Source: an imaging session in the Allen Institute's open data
# A motor cortex neuron that answers the start of a trial only during runs of reward

A neuron in the motor cortex of this mouse was connected to a water spout, so that its activity drew the spout towards the mouth. It earned 35 rewards in a row. Then it fell almost silent and missed five trials, came back with some of its fastest trials, and finally stopped altogether. Its response at the start of a trial went with how the last trial had ended. After a reward it usually rose within about a second. After a miss it never did.

The cortex around it did not simply go idle during these failures. Two cells that had fired with it before the task now fired again and again without it. This session shows little of the gradual learning that the task was built to study. It shows an existing group of cells being recruited whole, in part, or not at all.

## The circuit and the task

Layer 2/3 of primary motor cortex is a network of interconnected excitatory and inhibitory cells. It receives input from sensory cortex and thalamus, and drives the deeper neurons that project to the brainstem and spinal cord. A brain-computer interface makes one of these cells, the conditioned neuron, directly responsible for an outcome. The rest of the brain must find a way to make it fire.

The mouse was a head-fixed, ten-month-old male whose excitatory neurons made the calcium indicator GCaMP6s. A two-photon microscope recorded 19 times a second at a depth of 125 µm, near the top of layer 2/3. The experimenter chose 21 regions. Two overlapped others, which leaves 19 cells. Activity is given as the percentage rise in fluorescence above a cell's baseline, and a cell is called active when this exceeds 50%.

Each trial began, once the conditioned neuron was quiet, with the spout returning to its far position, followed by a tone. Whenever the neuron was brighter than a threshold, the spout stepped forward about 50 ms later, and the brighter the neuron, the faster the steps. If the spout covered 6 mm, or nine steps, within 10 s, a lick released water. The mouse was rewarded on 48 of 63 trials in under 12 minutes.

About four minutes of rest were recorded first. Between the rest and this run came two short blocks of the task, for which no traces survive. The mouse earned 12 rewards in 12 trials in the first, and 1 in 24 in the second. It was therefore not new to the task.

## Rewards and misses come in runs

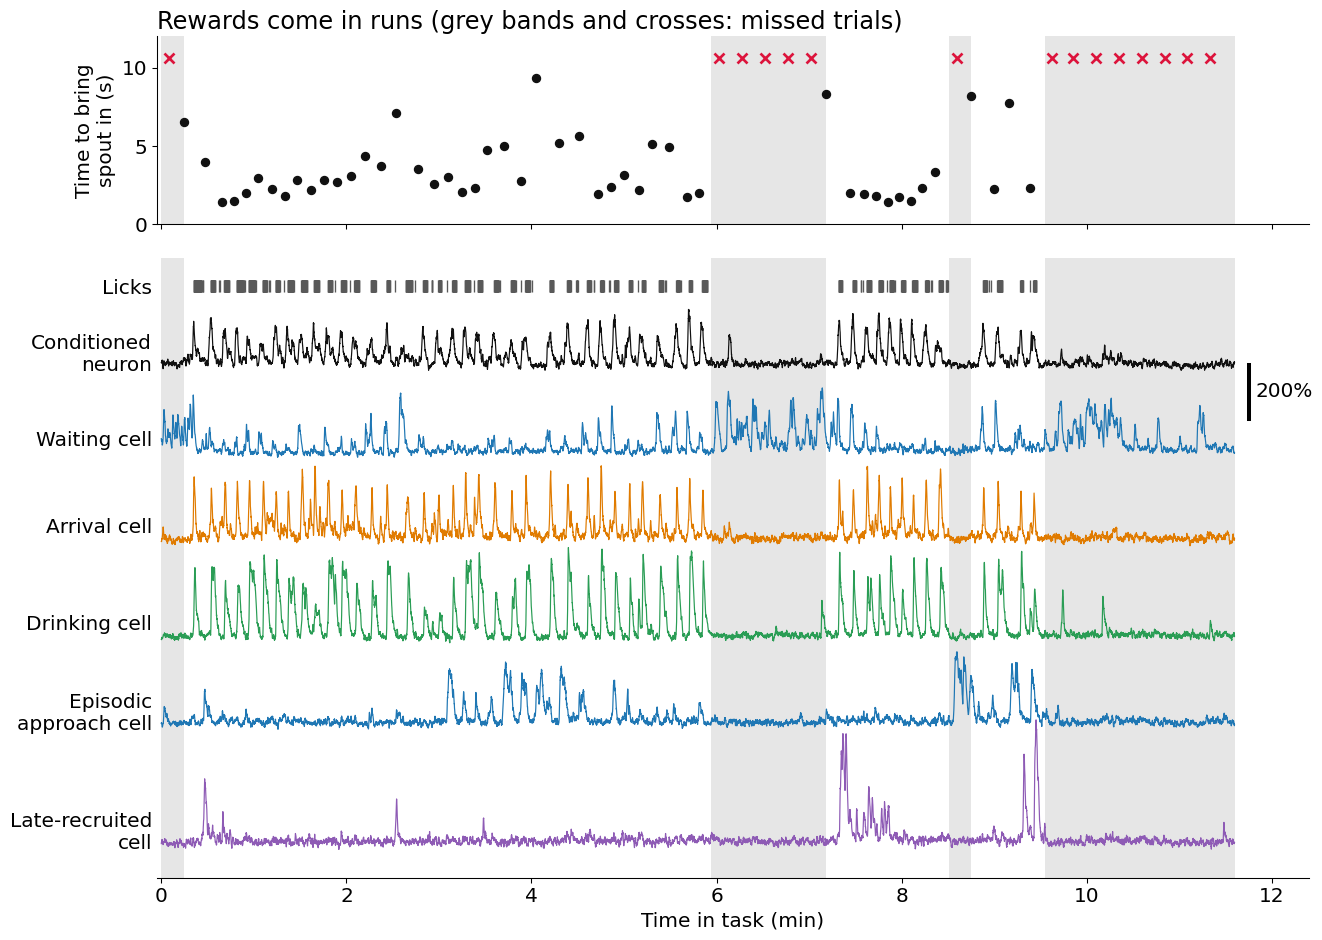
After an opening miss there were 35 rewards, 5 misses, 9 rewards, 1 miss, 4 rewards and 8 misses, the last cut short when the task was stopped. The outcome switched only 6 times, against 23 expected if the same trials were shuffled. A reward was followed by another on 45 of 48 occasions, a miss by a reward on only 3 of 14. The lapses began abruptly: the two long ones followed trials completed in 2.0 and 2.3 s.

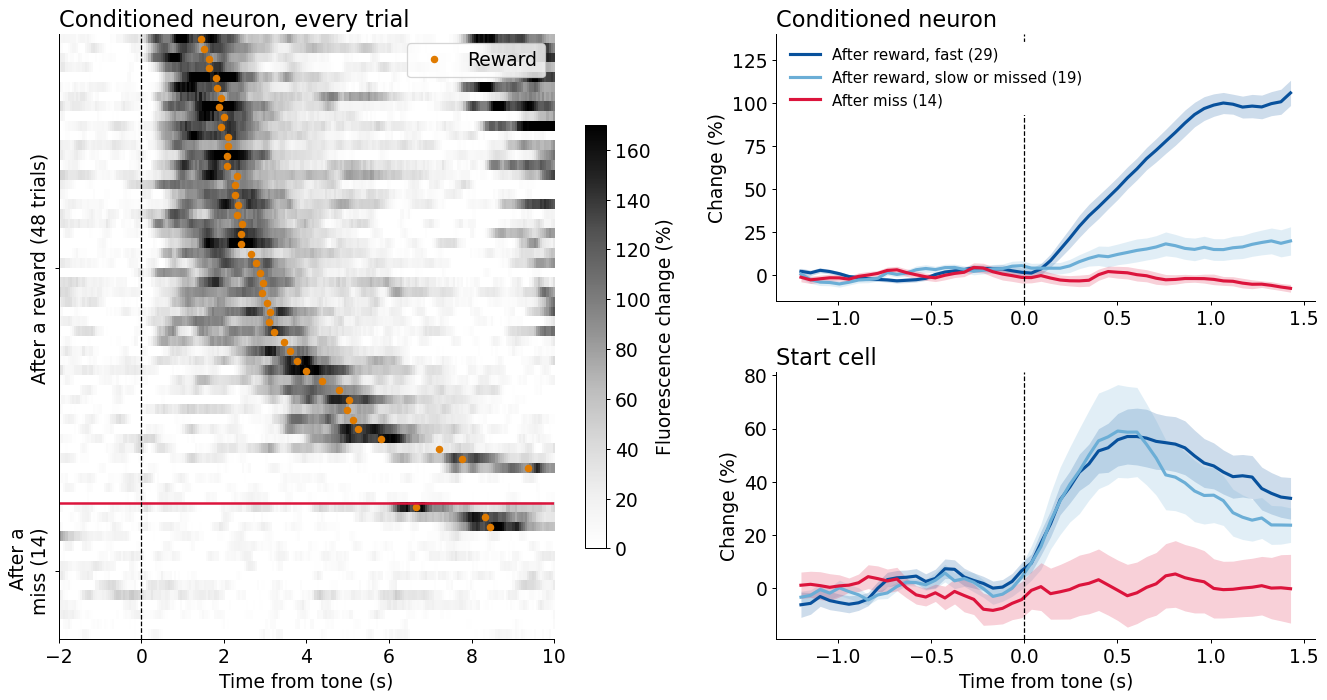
The difference was already present in the first 1.4 s after the tone, before any water could arrive. After a reward, the conditioned neuron rose by 50% on average, and by more than 25% on 33 of 48 trials. After a miss its average change was −2%, and it reached 25% on none of 14. Time in the session does not explain this. From the first long lapse onward, the response was 59% after rewards and −3% after misses.

Five other cells also rose at trial start. Together with the conditioned neuron they form what I will call the approach group, because they fire while the spout is awaited or coming in. After a reward the six rose by 13 to 50%. None rose reliably after a miss, but two of them, which I call the start cell and the waiting cell, were then often firing already. The waiting cell stood at 61% before the tone after a miss, against 4% after a reward.

The three escapes from failure came late in their trials, with the spout arriving 6.5, 8.3 and 8.2 s after the tone. The median after a reward was 2.6 s. These late bursts look self-generated. In two of the three cases, the prompt response was back on the very next trial.

Reward need not be the cause. All three lapses that followed a reward began with the conditioned neuron already unresponsive, rising by 11% at most. Other work shows that mice move between lasting engaged and disengaged states that track arousal (Hulsey and colleagues, 2024), and both the response and the rewards could follow such a state. Or water may raise motivation for some seconds, letting the tone take effect.

A third possibility is that the effective signal is not the tone. After a reward the spout withdraws all the way from the mouth, whereas after a miss it typically has only two steps to undo. Success would then supply the cue for the next success. After the one near miss, a withdrawal of seven steps was followed by a rise in the start and waiting cells, but not in the conditioned neuron. This session cannot separate the three accounts. Waning thirst may have contributed to the lapses too: licks in the four seconds after water fell from 25 over the first ten rewards to 18 over the last ten.

## The start signal can arrive and go no further

Even after a reward, the conditioned neuron was not the first to respond. The start cell and the waiting cell reached half their response 0.17 and 0.13 s after the tone. The conditioned neuron took 0.50 s. Its lag behind the start cell was 0.33 s, with a 95% interval of 0.18 to 0.45 s.

On average, the start cell responded about equally whether the trial went well or badly. It rose by 47% on the 29 trials finished within 3 s, and by 41% on the 19 that were slower or missed. It was erratic, however, passing 25% on 19 of the fast trials and only 8 of the others. The conditioned neuron rose by 73% and 15%, a difference that is expected, since it moved the spout. But two cells with no control over the spout also separated the trials: the waiting cell, at 43% against 19%, and a later-rising approach cell, at 52% against 20%.

Slow trials were mainly late ones. When the burst finally came it was nearly full size, peaking at 131% on trials lasting 5 s or more and 141% on those under 3 s. Activity in these 19 cells just before the tone did not predict the speed of held-out trials, although pre-trial activity does predict speed in recordings of hundreds of cells (Daie and colleagues, 2026 preprint).

So on some slow trials this patch of cortex registered the start, and no prompt burst followed. In other tasks, go signals reach motor cortex through the thalamus (Inagaki and colleagues, 2022), and the movement that such input releases depends on context (Dacre and colleagues, 2021). A brief start signal followed by a separate decision to act would fit these cells. The timing does not show that the early cells drive the later ones.

## Activity passes from group to group around the reward

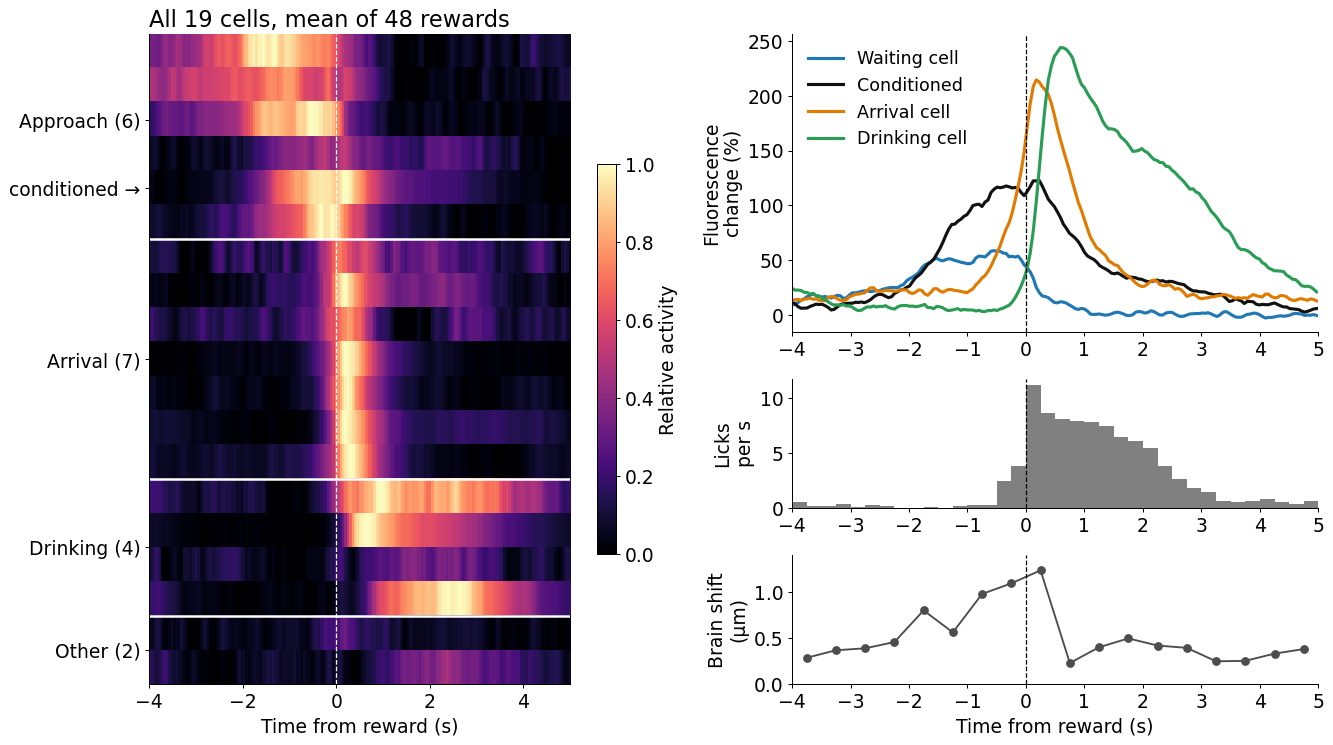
Around each reward, activity passed through three groups. The six approach cells reached half their peak at least 1.4 s before the water. Seven arrival cells reached half their peak in the last half second, about when the tongue first touched the spout, and all peaked within 0.3 s after the water. Four drinking cells peaked later, between 0.6 and 2.6 s.

The four strongest arrival cells were very dependable. They peaked at 160 to 215% and each responded on at least 44 of the 48 rewards. They did not follow licking as such. Between 1.5 and 2 s after the water they were down to 25–37%, while the tongue was still making six licks a second. On 25 unrewarded licking episodes they rose by less than 50%, against 113–168% for rewarded ones. They may mark the launch of a vigorous lick bout, or the feel of the spout arriving. The strongest drinking cell rose by 181% with water and not at all, on average, with unrewarded licks. Most of those episodes were just one or two stray licks after drinking, however, so water and sustained mouth movement cannot be told apart.

The waiting cell did the opposite. It fell from 53% in the second before water to 1% during the seconds after, dropping on 47 of 48 rewards. It was essentially never active in the four minutes spent, in total, between drinking and the next trial. The start cell shut off too. Local inhibition recruited by licking could do this, as could the withdrawal of an input that sustains waiting. Inhibitory cells were not labelled.

The conditioned burst probably accompanied a movement. The brain shifted sideways by more than 1 µm in 19 of 38 measurements from the last second before reward, but in only 8 of 85 during drinking. The shifts did not create the signal. The neuron stood at 119% when the brain had shifted and 104% when it had not, and similar shifts during lapses left it at 11%. Shifts peaked as the water arrived, but often accompanied bursts before the first lick. The neuron may take part in an effort of the trunk, limbs or jaw.

## The group existed at rest, and came apart in lapses

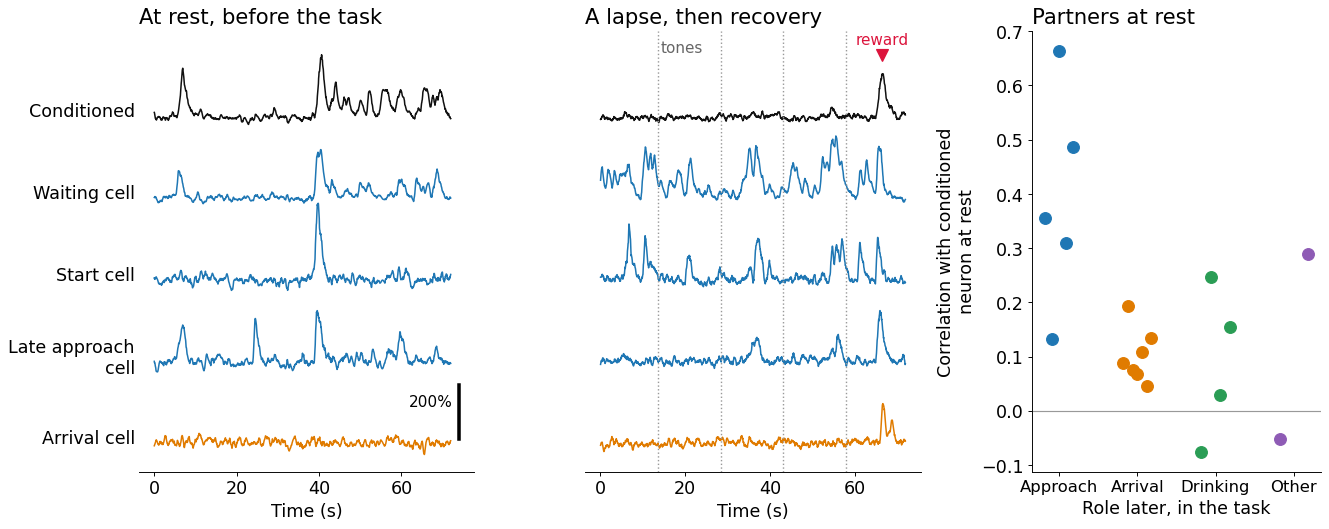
Before any trials that day, the conditioned neuron was already firing with its future partners. Its four strongest correlations at rest, 0.66, 0.49, 0.36 and 0.31, were all with approach cells, led by the waiting cell. The five other approach cells averaged 0.39 and the remaining thirteen cells, most of them nearly silent, 0.10. One large shared burst supplied over half of the start cell's correlation, but without it the group figures were still 0.31 and 0.12.

The four strong arrival cells were different. They correlated with the conditioned neuron at 0.39 to 0.60 during rewarded trials, but only 0.05 to 0.13 at rest, when they averaged under 20% even during its large bursts. The link between approach and arrival therefore seems to run through the outside world: the neuron moves the spout, and the spout prompts the tongue. The links within the approach group needed no spout. They probably reflect shared input or local connections, which could have been shaped by training on earlier days.

A lapse was not a return to this resting pattern. During the 220 s of lapses, 17 of the 19 cells were less active than in rewarded trials. The exceptions were the waiting cell and the start cell, which now had no drinking to shut them off. The waiting cell was active for 42% of lapse time, against 6% of rest and a third of the time spent awaiting the spout on rewarded trials. The start cell was active for 19% of lapse time and 3% of rest. The conditioned neuron went the other way, at 1% and 12%.

A quiet conditioned neuron is what defines a lapse, so that last comparison is no surprise. The vigorous firing of its closest partner is. In the dozen seconds of rest when the waiting cell was active, the conditioned neuron averaged 83%. At such moments during lapses it averaged 8%. These two cells must differ, at least in part, in the excitation or inhibition they receive. The brain settled about 4 µm to one side during the first long lapse, but this did not hide the neuron, whose later bursts were undimmed.

The waiting cell's firing argues against a mouse that had merely become drowsy. My guess is that it was still waiting, or making attempts that lacked the one component the conditioned neuron needs. Only in the last minute did the waiting cell subside, to 13% of the time, which may be when the mouse really gave up. The pattern was not universal. In the single-trial lapse late in the session, the waiting cell stayed silent while a different approach cell was active 70% of the time.

## The conditioned neuron changed only modestly

Across many sessions of this task, Daie and colleagues found that conditioned neurons roughly doubled their activity within 40 trials, and increased it more than their neighbours did. Here the neuron was already bringing the spout in within 1.4 s on the fourth trial. Its early response showed no trend afterwards, with a rank correlation with trial number of 0.05. The median time to bring the spout in was 2.2 s for the first ten rewards and 2.3 s for the last ten.

Around the eighth trial the task was made harder, so that the same fluorescence moved the spout 30% more slowly. The neuron's peak grew from 122% over the first 24 rewards to 149% over the last 24, which would offset part of that change. But the growth began only about twenty trials later. Five other cells grew proportionally more, though less consistently, three of them in the approach group. Even the brightest burst in the task did not exceed the brightest at rest.

The mouse appears to have used a pattern it already had, somewhat more forcefully as time went on. Any rapid learning may have taken place in the earlier blocks.

## Two cells came and went

Most cells kept their place in the sequence. Their average time course around reward in the first half of the session matched that in the second half with a median correlation of 0.90. For the conditioned neuron it was 0.97. Two cells, the bottom traces of the first figure, instead took part only for stretches of trials.

One approach cell averaged 11% while waiting for the spout over the first 19 trials. It jumped to 106% for the next nine, sank to 20% for 22 trials, and returned to 93% for five more. This clustering was far beyond that of shuffled trials. Its activity had no clear relation to trial speed, and the brain's average position changed by only about half a micrometre when it first switched on. The same reward was thus earned with and without this cell. It may follow a posture that the mouse adopted for a minute or so. Since reward depends on only one neuron, nothing in the task holds the others fixed.

The other cell ignored most rewards, with a median response of 7%, and its two large early bursts came as the spout withdrew. On the first water after 89 s without any, it reached 293%, and it responded more weakly to the next three rewards. It then went quiet until the last two rewards of the session, which drew 152% and 317%. A signal for unexpected reward is tempting but fits badly: the other two rewards that followed misses drew only 3% and 15%. An occasional mouth or paw movement is a plainer guess.

Just one of the 19 cells showed no convincing relation to the task. It had occasional calcium events of its own, but its rise at reward, about 20%, matched the faint brightening shared by all the regions.

## How far this reaches

These are hand-picked cells from one mouse, so the group sizes do not describe the cortex at large. The traces include light from surrounding axons and dendrites. That matters for the weaker arrival and drinking cells, but cannot explain large responses with different timing, or a cell that falls as its neighbours rise. No video or pupil record was available, so every statement about posture and motivation is an inference. The task program also issued a trigger meant for blue-light stimulation between trials, typically 2.4 s long after misses and 1.4 s after rewards. The traces show no clear sign of it, and the records do not say whether a light was connected.

The main result rests on 14 trials after misses, drawn from only four episodes. It suggests a direct test: after a miss, bring the spout to the mouth without water and withdraw it again. If the conditioned neuron then responds, its runs of success were sustained by the movement of the spout. If it needs the water, they were sustained by reward. If neither wakes it, the lapses are a state of their own.

